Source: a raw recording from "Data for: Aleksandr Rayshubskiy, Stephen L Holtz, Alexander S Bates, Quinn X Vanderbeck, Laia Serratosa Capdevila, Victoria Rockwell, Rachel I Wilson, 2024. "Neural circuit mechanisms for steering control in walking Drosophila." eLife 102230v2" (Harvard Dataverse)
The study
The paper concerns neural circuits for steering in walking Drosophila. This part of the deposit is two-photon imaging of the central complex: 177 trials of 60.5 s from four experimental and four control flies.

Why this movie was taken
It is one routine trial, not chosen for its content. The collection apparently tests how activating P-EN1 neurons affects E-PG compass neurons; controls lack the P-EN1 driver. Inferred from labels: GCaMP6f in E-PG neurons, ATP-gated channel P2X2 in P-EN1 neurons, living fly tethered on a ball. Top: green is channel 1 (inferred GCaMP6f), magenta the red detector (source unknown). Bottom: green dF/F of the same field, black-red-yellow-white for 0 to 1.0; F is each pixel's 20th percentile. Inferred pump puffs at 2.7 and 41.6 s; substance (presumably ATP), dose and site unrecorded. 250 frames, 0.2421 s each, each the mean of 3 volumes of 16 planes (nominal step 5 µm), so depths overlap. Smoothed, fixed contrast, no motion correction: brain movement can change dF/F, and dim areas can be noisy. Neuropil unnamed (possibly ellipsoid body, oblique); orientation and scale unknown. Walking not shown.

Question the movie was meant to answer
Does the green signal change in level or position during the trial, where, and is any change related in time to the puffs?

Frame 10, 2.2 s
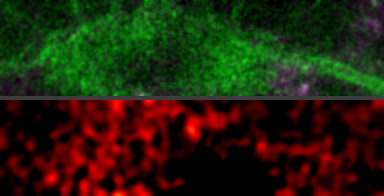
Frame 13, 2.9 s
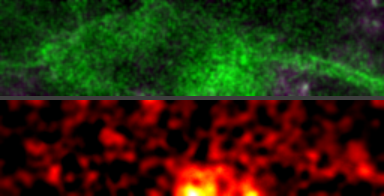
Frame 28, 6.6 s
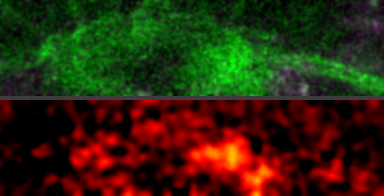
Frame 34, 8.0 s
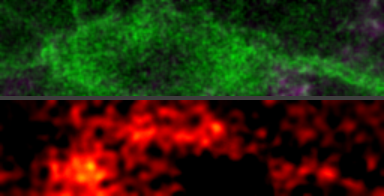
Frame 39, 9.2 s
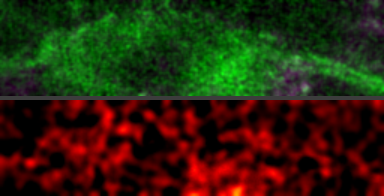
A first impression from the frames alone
The patch may have two kinds of silence: a deep, uniform one and a shallow, patchy one. Frames: at 1.7-2.2, 8.0, 10.2, 11.9, 35.0 and 53.0-53.5 s most of the patch is uniformly at or below its baseline, a coherent hole with dimmer GCaMP6f. At 17.0, 31.1, 40.6 and 59.3 s it is merely patchy around baseline. The deep form mostly accompanies activity in the limb or arc, strong at 8.0 and 53.0 s, weak or diffuse at the others. The shallow form comes with no visible bump elsewhere. Established: ring attractor models use broad inhibition from the active bump. Inference: deep silence may be active suppression by a bump elsewhere, while shallow silence may be a weakened bump with little inhibition. This could help separate a bump that moved from one that collapsed. A bump below the field complicates the reading.

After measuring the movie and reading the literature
Compass dimming: two kinds of silence not shown
In one fly's brain compass the brightest spot goes quiet by varying amounts, tending to be dimmer when the opposite side is brighter, but two distinct kinds of silence could not be shown and an ordinary moving or fading heading signal is enough to explain it.

Stated first: the tests that would settle the mechanism (whole-ring imaging with walking, silencing inhibition, recording voltage) cannot be run here, and the test for two levels has low power.

EPG neurons carry one bump marking heading. The source paper confirms that these neurons were imaged and that the bump is single and often moves by itself. The first reader proposed a deep uniform silence, perhaps imposed by a bump elsewhere, and a shallow patchy one, perhaps a weakened bump.

Seen: all 8 listed deep frames lie below the patch baseline and all 4 shallow ones above it, and two deep runs last 8-11 frames. Not seen: a difference in texture. Unclipped pixel scatter is the same, and the uniform look comes from the colour scale cutting low values to black.

Two discrete levels are not shown. Unimodality was not rejected in 4 of 4 movies with patch dynamics, and the two-component quiet tail is no stronger than in autocorrelated surrogates. Yet the same test found planted levels in only 5 of 20 cases at the measured noise, and trough depths have a gap. Two states are unlikely to be established by this movie, not disproved.

The link with activity elsewhere is partial. In fly 19 the quiet patch is dimmer when the limb is brighter, in 2 of 2 trials. It is not significant in control fly 02 and reversed in fly 22. Within deep frames alone there is no relation in the main movie, and only 6 of 22 deep runs over four movies have a visible bump in limb or arc. The others may have one below the field.

The favoured account, inferred, is one bump moving and fading. Shallow minus deep has the active patch's footprint in both fly 19 trials (r 0.78, 0.95), as residual activity would. A multiplicative suppression would look alike. GCaMP6f near its floor cannot separate inhibition from lost excitation.

Processing matters. Each frame is an average of three volumes and a projection over depth, so axial movement could change brightness, and a bump below the field is lost. In the main movie's quiet frames the red channel and opposite tract do not follow the patch, but over all frames red does weakly, and in trial 32 and fly 02 the opposite tract does. The fly 19 replicate is therefore less clean than the main movie.

The nearest paper is the source itself, which excludes trials with faded bumps by population-vector magnitude. Graded bump amplitude and global inhibition in models are known. What remains new is an untested idea about the floor.

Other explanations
1. Active suppression by a bump elsewhere beyond its departure (may coexist with the above): about 10% that it contributes measurably. For: limb relation in fly 19; global inhibition in EPG models. Against: no relation within deep frames (rho -0.11, p=0.60 main; -0.41, p=0.10 trial 32), 6 of 22 deep runs with visible activity elsewhere, fly22 opposite. The decisive test, silencing inhibition or recording voltage, cannot be run here.

2. Two discrete quiet levels: about 10%. For: trough gap and tail BIC. Against: unimodality and surrogates, with low power.

3. Brain movement, focus or recording drift as main cause: about 5% in the main movie, more in trial 32. Against (main): shifts in listed deep frames 0.3 px or less; opposite tract and red unrelated in quiet frames (-0.04, p=0.80; 0.18, p=0.37). For: over all frames red does correlate with the patch in the main movie (0.32, p=0.031); in trial 32 the opposite tract falls with the patch in quiet frames (0.42, p<0.005); in fly02 it also does (0.36, p=0.048) and red is negative (-0.50, p=0.04). Axial motion cannot be measured in the averaged projection.

4. Display: accounts for 'uniform versus patchy', not the mean differences.

5. Puffs: no formal test. Deep runs in the main movie begin at frames 5, 40, 45, 220 and 229, mostly not just after the puffs at 2.7 and 41.6 s; trial 32, with no puff logged, also has two.

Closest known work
Nearest: PMC12279373 (opened, passages). Same: this dataset, one moving bump, faded bumps recognised by PVA magnitude. Different: no off-bump floor analysis in passages read.
PMC5440168 (opened, passages): EPG bump amplitude varies with angular velocity and falls when P-EN output is blocked; model includes recurrent inhibition. Concerns the bump, not the floor.
PMC12321575 (opened, passages): bump amplitude (peak minus trough) and width vary with cue; model with global inhibition. No sector-floor test in passages read.
PMC9729112 (opened, passages): bump amplitude rises with rotational speed; model with global inhibition.
PMC9477501 (opened, passages): all-to-all inhibition among ring neurons, anatomy.
What is left as new: only an untested possibility that floor depth tracks bump strength elsewhere.

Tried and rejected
Two-component mixtures for the quiet tail: preferred in places, matched by surrogates. Unimodality with a planted two-level control: not rejected, but power low at SD 0.065. Spatial uniformity as a state marker: no difference. Arc as correlate: weak and inconsistent. Removing limb-bump epochs: correlation survived. Movement, red and opposite-tract controls: clean in quiet frames of the main movie, not in trial 32 or fly02. My first statement that the left tract does not dip holds only for the main movie; in trial 32 it is 0.007 deep and 0.054 shallow. Searches for an off-bump floor found models, anatomy and amplitude work only.

